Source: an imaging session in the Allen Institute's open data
# Fast motion quiets the upper visual cortex, while one thin tier of cells reports it best

A bold pattern sweeping quickly across the eye might be expected to excite the visual cortex. In this mouse it did the opposite. The fastest gratings left the upper layers of primary visual cortex (V1) less active, on average, than an empty grey screen did. Yet about 200 to 240 µm below the surface lay a tier rich in neurons that responded vigorously to those same gratings and reported their direction almost without error. Forty micrometres deeper, suppression was at its strongest.

The animal supplied a second surprise. It had no task and no reward, but it surged forward when a grating appeared and slowed when it vanished, hundreds of times over. Its legs traced out a contrast response curve that can be set beside that of its neurons.

## The circuit and the experiment

Signals from the eye pass through the thalamus to V1, arriving mainly in layer 4. Layer 4 drives layer 2/3, which sends its output to other cortical areas. Inhibitory neurons set how much gets through. Those expressing somatostatin (SST) respond to large, strong patterns and inhibit the excitatory cells. Those expressing vasoactive intestinal peptide (VIP) inhibit the SST cells and so lift that brake.

The mouse, a five-month-old male, made the calcium sensor jGCaMP8s in excitatory and inhibitory neurons alike, so cell types cannot be told apart here. The sensor was tethered to ribosomes, which concentrates it in cell bodies. A two-photon microscope followed 2,662 neurons in a column 400 µm wide, at eight depths from 43 to 323 µm, about 11 times a second for an hour. These depths should span layer 1, layer 2/3 and perhaps the top of layer 4. Activity is given as percentage change in fluorescence (ΔF/F). Its zero is each cell's own baseline, which need not mean silence.

The head-fixed mouse was free to run on a disc. It saw 1,092 gratings of one stripe width, each drifting in one of eight directions for two seconds, with one second of grey between them. Two blocks varied contrast from 5% to 80% at a drift rate of 1 Hz. Two others varied drift rate from 1 to 15 Hz (25 to 375 degrees per second) at 80% contrast. There were also 28 blank trials and a six-minute grey interval. The logged stimulus times lagged the responses of both neurons and mouse by one second, so onsets here are inferred by removing that lag.

Almost every neuron (99%) varied with the stimulus more than chance allows, although some of that is signal shared with surrounding tissue. A smaller set, 43%, was strongly driven by at least one high-contrast grating.

## Fast gratings push the population below its grey-screen level

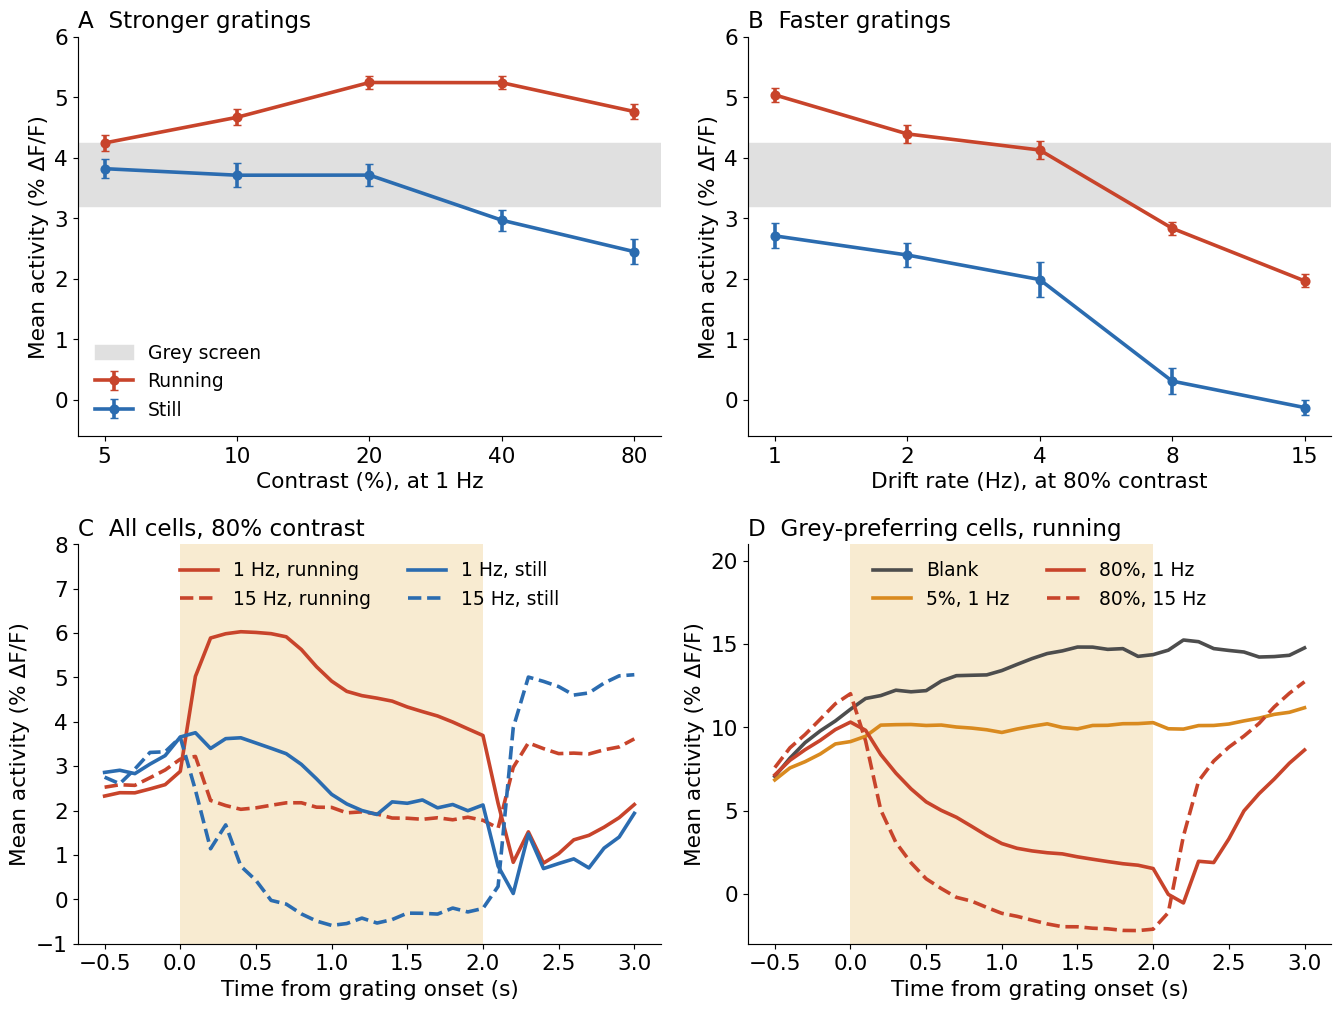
Mean activity fell steadily as gratings sped up (panel B; error bars in all figures are standard errors). In the running mouse it dropped from 5.0% at 1 Hz to 2.0% at 15 Hz. In the still mouse it dropped from 2.7% to −0.1%. A grey screen sustained more than the fastest grating did in either state: 3.2% on blank trials during running, and 4.1 to 4.3% in the long grey interval (together, the grey band).

During running, a slow grating excited 42% of neurons and suppressed 9%, averaged over directions. The fastest grating excited 17% and suppressed 31%. The fall began within 0.2 seconds (panel C). It was deepest when the animal was motionless, appearing on 25 of 26 such trials, so running-related brain movement cannot explain it. It also recurred in both drift-rate blocks, half an hour apart. Its extent is less certain than its sign. With all the glow of surrounding tissue subtracted, the mean still fell, but 24% of cells were suppressed and 19% excited.

Slow and fast gratings also ended differently. When a slow one stopped during running, mean activity plunged from 3.7% to 0.8% within 0.2 seconds and recovered only gradually. When a fast one stopped, activity jumped up, and across both states 10% of neurons overshot their grey-screen level. Fewer than 1% did so after a slow grating.

Other work shows that mouse V1 favours slower changes than its thalamic input does (Camillo and colleagues, 2020). Simply ignoring fast input, however, would leave activity at the grey level. A plausible explanation is that fast input still recruits inhibition after most excitatory cells have ceased to follow it, and that the overshoot marks their release. Reduced drive from the thalamus could look much the same.

## A tier near 240 µm carries fast motion best

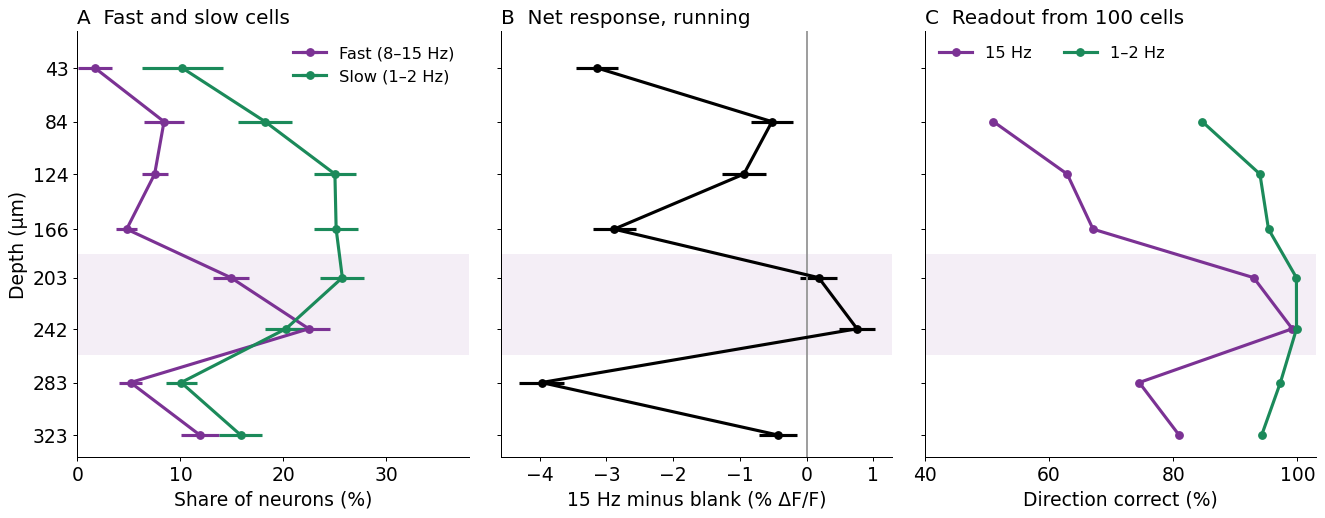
In all, 282 strongly driven neurons consistently preferred 8 or 15 Hz, and 538 consistently preferred 1 or 2 Hz. The slow cells made up a steady 20 to 26% of neurons from 124 to 242 µm. The fast cells were far more concentrated (panel A, with the tier shaded). They formed 5% of neurons at 166 µm, 15% at 203 µm, 22% at 242 µm and only 5% at 283 µm. The two planes of the tier held 31% of all neurons but 54% of the fast ones.

In their preferred direction these cells gave about three times as much at 15 Hz as at 1 Hz. They were at least as sharply tuned to the orientation of the stripes as the slow cells, though less particular about which way the stripes moved.

During running, the tier held its mean activity at or above the blank level under a 15 Hz grating, while the planes on either side sank (panel B). Those at 84 and 323 µm also stayed close to blank. The tier did not escape suppression: 36% of its neurons were suppressed, against 23% at 166 µm and 59% at 283 µm, but its fast cells made up the loss. In the still mouse they no longer did, and every depth fell below its grey-screen level.

One hundred neurons at 242 µm identified the direction of a 15 Hz grating on 99% of test trials. The same number managed 67% at 166 µm and 75% at 283 µm (panel C). The tier's lead was widest at rest, since during running all three depths reached about 80% or better. For slow gratings, all three reached 95% or better.

The excess at 242 µm appeared in both blocks, in all four quarters of the field, and among dim and bright cells alike. It survived full subtraction of surrounding tissue. Nor was it one set of cells seen twice, since only 8 of the 62 fast cells at 203 µm lay directly above one at 242 µm.

Two things temper the picture. The tier was more responsive in general, and slow cells also halved just below it. Among strongly driven cells alone, 38% were fast at 242 µm, against 11% at 166 µm and 20% at 283 µm. Fast cells also rose again at 323 µm, to 12% of all neurons and 30% of strongly driven ones, so the tier has no monopoly.

Lower layer 2/3 cells are known to receive more input from layer 4 and to respond more robustly than upper ones (Weiler and colleagues, 2022). That study described a smooth gradient, whereas the profile here has a sharp lower edge. One guess is that the tier is a class of deep layer 2/3 cells with privileged access to fast thalamic signals, and that the edge marks the border with layer 4. No anatomical marker confirms this.

## One neuron in nine prefers an empty screen

The grey screen was far from a resting condition for 284 neurons, 11% of the total. Strong gratings in every direction pushed them below their blank level (panel D of the first figure). During running they averaged 13.7% on blank trials, 10.1% with the faintest grating, 3.4% with a strong slow one and −0.9% with a strong fast one.

Their preference held in the separate six-minute grey interval, when 99% of them were more active than during strong gratings. They stayed active throughout it, so they signal a continuing absence of pattern as well as its disappearance. After a grating they recovered over two to three seconds, and the usual one-second gap never let them finish. They were suppressed in the still mouse too, and their share was unchanged by full subtraction of surrounding tissue.

Such cells occurred at every depth. They were commonest in the sparse top plane (17 of 59 cells), and made up 5 to 15% elsewhere. VIP neurons are known to be suppressed by strong gratings and excited by faint ones (Millman and colleagues, 2020). Some of these cells may belong to that class, but only about 6% of them were excited by their best faint grating. They are also too numerous for VIP cells alone, so many are likely to be excitatory neurons held down by pattern-driven inhibition.

## The gratings paced the mouse

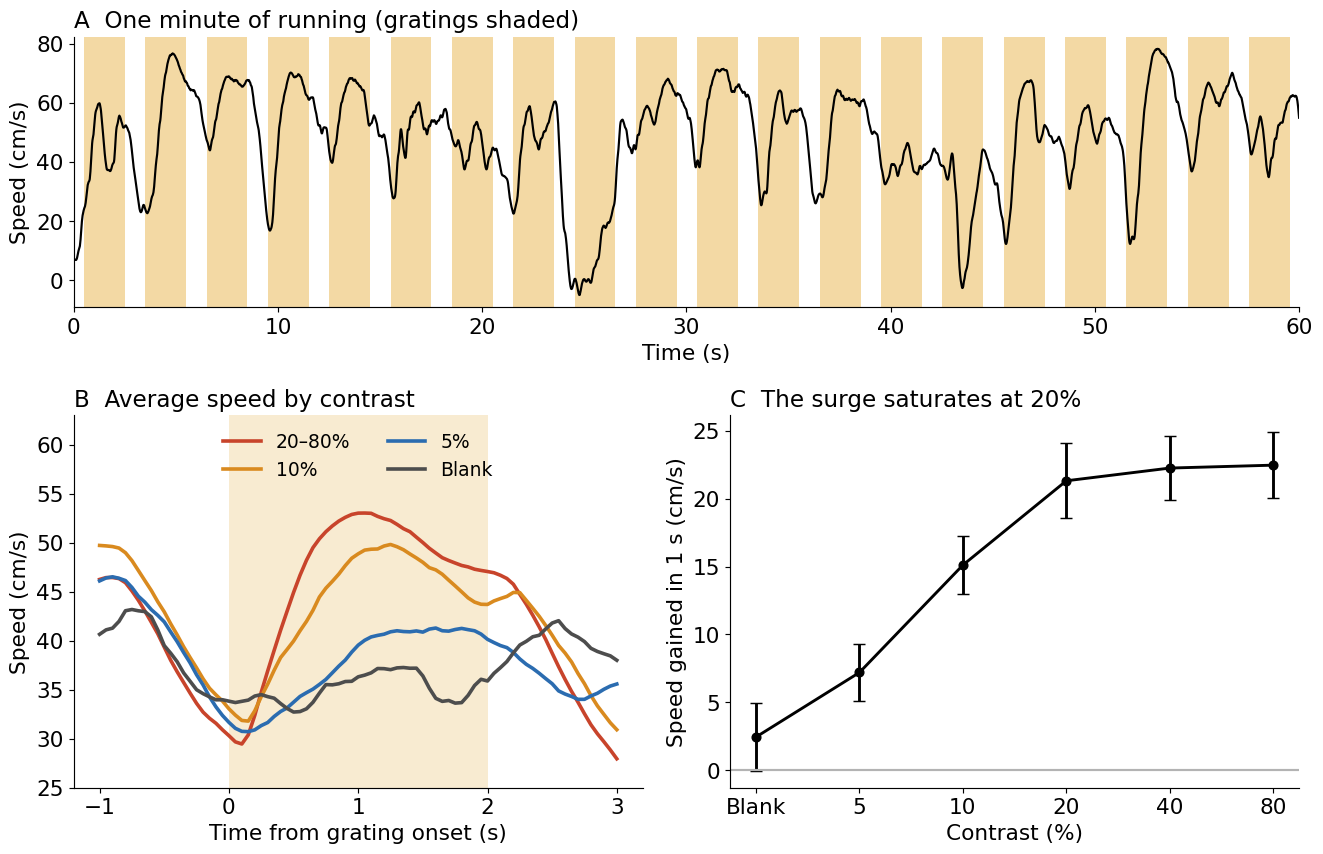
The mouse ran for 68% of the session, at a median of 42 cm/s, and its speed rose and fell with the screen (panel A). When it was already running, a slow grating of 20% contrast or more took it from 30 to about 52 cm/s within a second. Speed turned upward about 0.15 seconds after onset. In the second after the grating ended, the mouse lost 19 cm/s.

This was a response to seeing, and the three-second rhythm alone did not produce it. When a blank replaced the expected grating, the mouse gained only 2 cm/s. It gained 7 cm/s at 5% contrast, 15 cm/s at 10%, and 21 to 23 cm/s at every higher contrast (panels B and C). The gain at 10% was clearly above blank, while the gain at 5% was not.

Horizontal drift was more effective than vertical drift, at 17 against 11 cm/s. Slow gratings were more effective than fast ones in the same blocks, at 13 against 6 to 8 cm/s. The surge also faded: the same strong, slow grating added 26 cm/s in the first block and 9 cm/s in the last. About half of that change arose because the mouse came to run faster between gratings. Gratings seldom roused it from rest, doing so on only 11 of 274 occasions.

Moving patterns are known to steer running mice by reflex (Kirkels and colleagues, 2018). This surge may be a related reflex, or a burst of arousal that habituates. A habit from earlier training is also possible, since the animal's history is not recorded here. The session cannot show whether V1 commands it. For a given grating and starting speed, activity in the first 0.3 seconds predicted the size of the surge modestly (correlation 0.38), and little better than activity before the grating appeared (0.31).

## Running reverses the net effect of a strong, slow grating

In the long grey interval, which held only a minute of stillness, running barely changed mean activity. With a strong, slow grating present, it changed the direction of the response (panel A of the first figure). In the running mouse, raising contrast from 5% to 20% lifted mean activity from 4.2% to 5.2%, though about half of that rise was lost at full strength. In the still mouse, activity stayed flat up to 20% contrast and then fell, from 3.8% at the faintest to about 2.5% at the strongest. Both contrast blocks showed this difference, and the surges in speed did not explain it.

Individual neurons differed. For identical gratings, running raised activity in 57% of cells and lowered it in 12%. With surrounding tissue fully subtracted, the figures were 40% and 17%. Each cell's change was stable, correlating at 0.77 between the two halves of the session. Running-suppressed cells were commonest near the top of layer 2/3, falling from 21% at 84 µm to 6% at 323 µm. Forty random neurons told running from stillness with 85% accuracy, and 160 with 93%.

Part of this cell-by-cell variety is probably optical. Dark shadows, presumably of blood vessels, crossed the field, and running brightened twice as many cells along one side of them as along the other, as if the tissue shifted beneath them. Suppression by fast gratings showed no such pattern.

Responses to a cell's preferred grating roughly doubled with running. On test trials the gain was 2.1 to 2.3 for fast gratings and 1.6 for slow ones. That would fit the report that running favours fast signals as early as the thalamus (Aydın and colleagues, 2018). The evidence here is mixed, though, because the strictly fast and strictly slow cells both gained about twofold.

The probable mechanism is a shift in balance. At rest, the inhibition recruited by a large grating would outweigh the excitation of the few cells tuned to it, and running would strengthen the excitation enough to tip the sum. Arousal accompanies running and may be the real cause, as pupil size was not available.

## Faint gratings are plain to the cortex

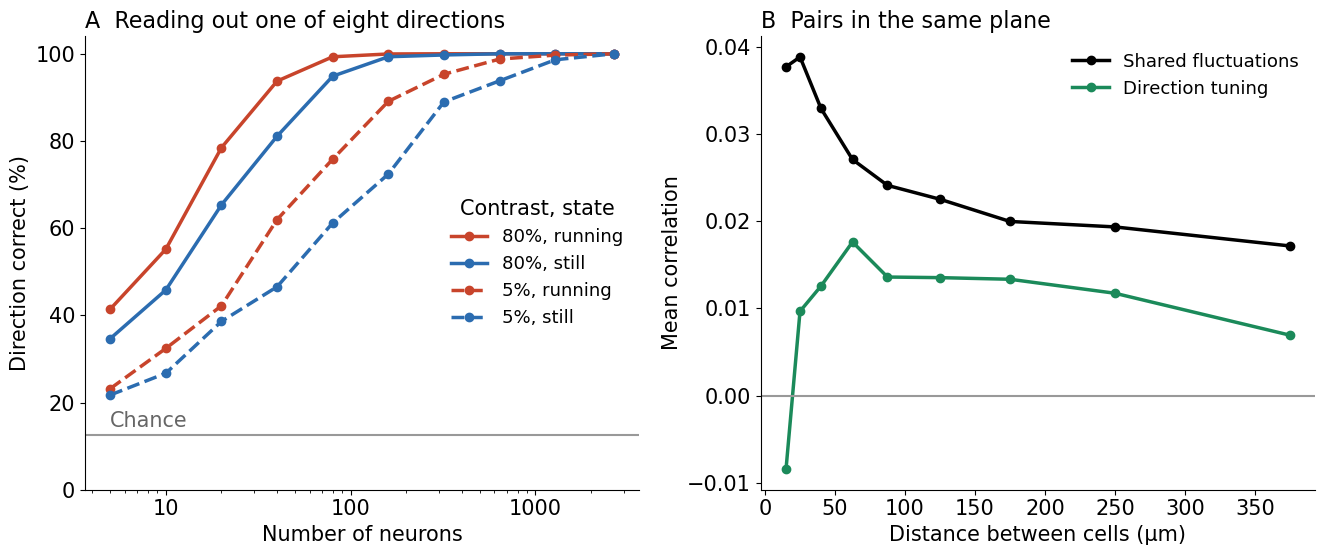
At 5% contrast the mouse barely reacted, but its cortex was in no doubt. From the whole population, a simple weighted sum of activity named the correct direction on all 95 running or still test trials, where chance is one in eight. It was also right on all 20 faint trials on which a running mouse failed to speed up. A single moment, 0.3 seconds after onset, already gave 81% accuracy. Whatever limits the surge at low contrast, it is not a lack of information in V1.

Faintness did raise the number of neurons needed (panel A). For strong, slow gratings, 40 random cells gave 94% accuracy during running and 81% at rest. At 5% contrast, 160 cells during running or 320 at rest gave 89%. Running kept an advantage when the two states had equal numbers of trials. Even the deeply suppressed cortex of the still mouse identified all 26 of its 15 Hz gratings, so low mean activity did not mean a lost message.

Faint gratings also exposed a bias. At 5% contrast, 206 neurons favoured front-to-back over back-to-front motion (assuming the usual screen layout), and only 65 favoured the reverse. Full subtraction of surrounding tissue left a ratio of two to one. Mean activity during running was 5.4% against 3.4%, a gap that running speed did not explain. At 80% contrast the bias had gone, with 329 cells against 386. Millman and colleagues found the same low-contrast bias in VIP cells and layer 2/3 excitatory cells. They proposed that VIP cells amplify weak motion of the kind produced by moving forward, and that mechanism may apply here.

## Neighbours share weak fluctuations but hardly share preferences

Although depth mattered for speed, sideways position said almost nothing about preferred direction (panel B, with surrounding tissue fully subtracted). The direction tuning of two cells correlated at about 0.01 at most separations, whereas a typical cell matched its own tuning on separate trials at 0.94. Cells stacked in adjacent planes looked slightly more alike, at 0.05 against 0.025 by chance. Most of that excess vanished with the surrounding glow, as did a small excess between close neighbours. There is no firm evidence here for miniature columns.

Trial-to-trial fluctuations did depend on distance. During running they correlated at 0.038 for cells 10 to 30 µm apart, 0.024 at 75 to 100 µm, and 0.017 beyond 300 µm. Slow drift in brightness supplied up to a third of this, and without it the range was 0.025 to 0.013. A shallower decline, from 0.017 to 0.011, held between planes at least 80 µm apart, where overlapping cell bodies cannot be responsible. Nearby neurons may draw on common local input that is indifferent to direction, although shared changes in blood flow could look similar.

## What one column can show

These measurements come from one hour in one column of one mouse, and the mechanisms are inferences. Within those limits, the upper cortex looks like a circuit that is already busy on a grey screen and encodes a pattern by lowering activity as well as raising it. Contrast, speed and running set the balance between the two. The fast tier is the result most in need of a second animal and of molecular labels, which could show whether it is a distinct cell type.

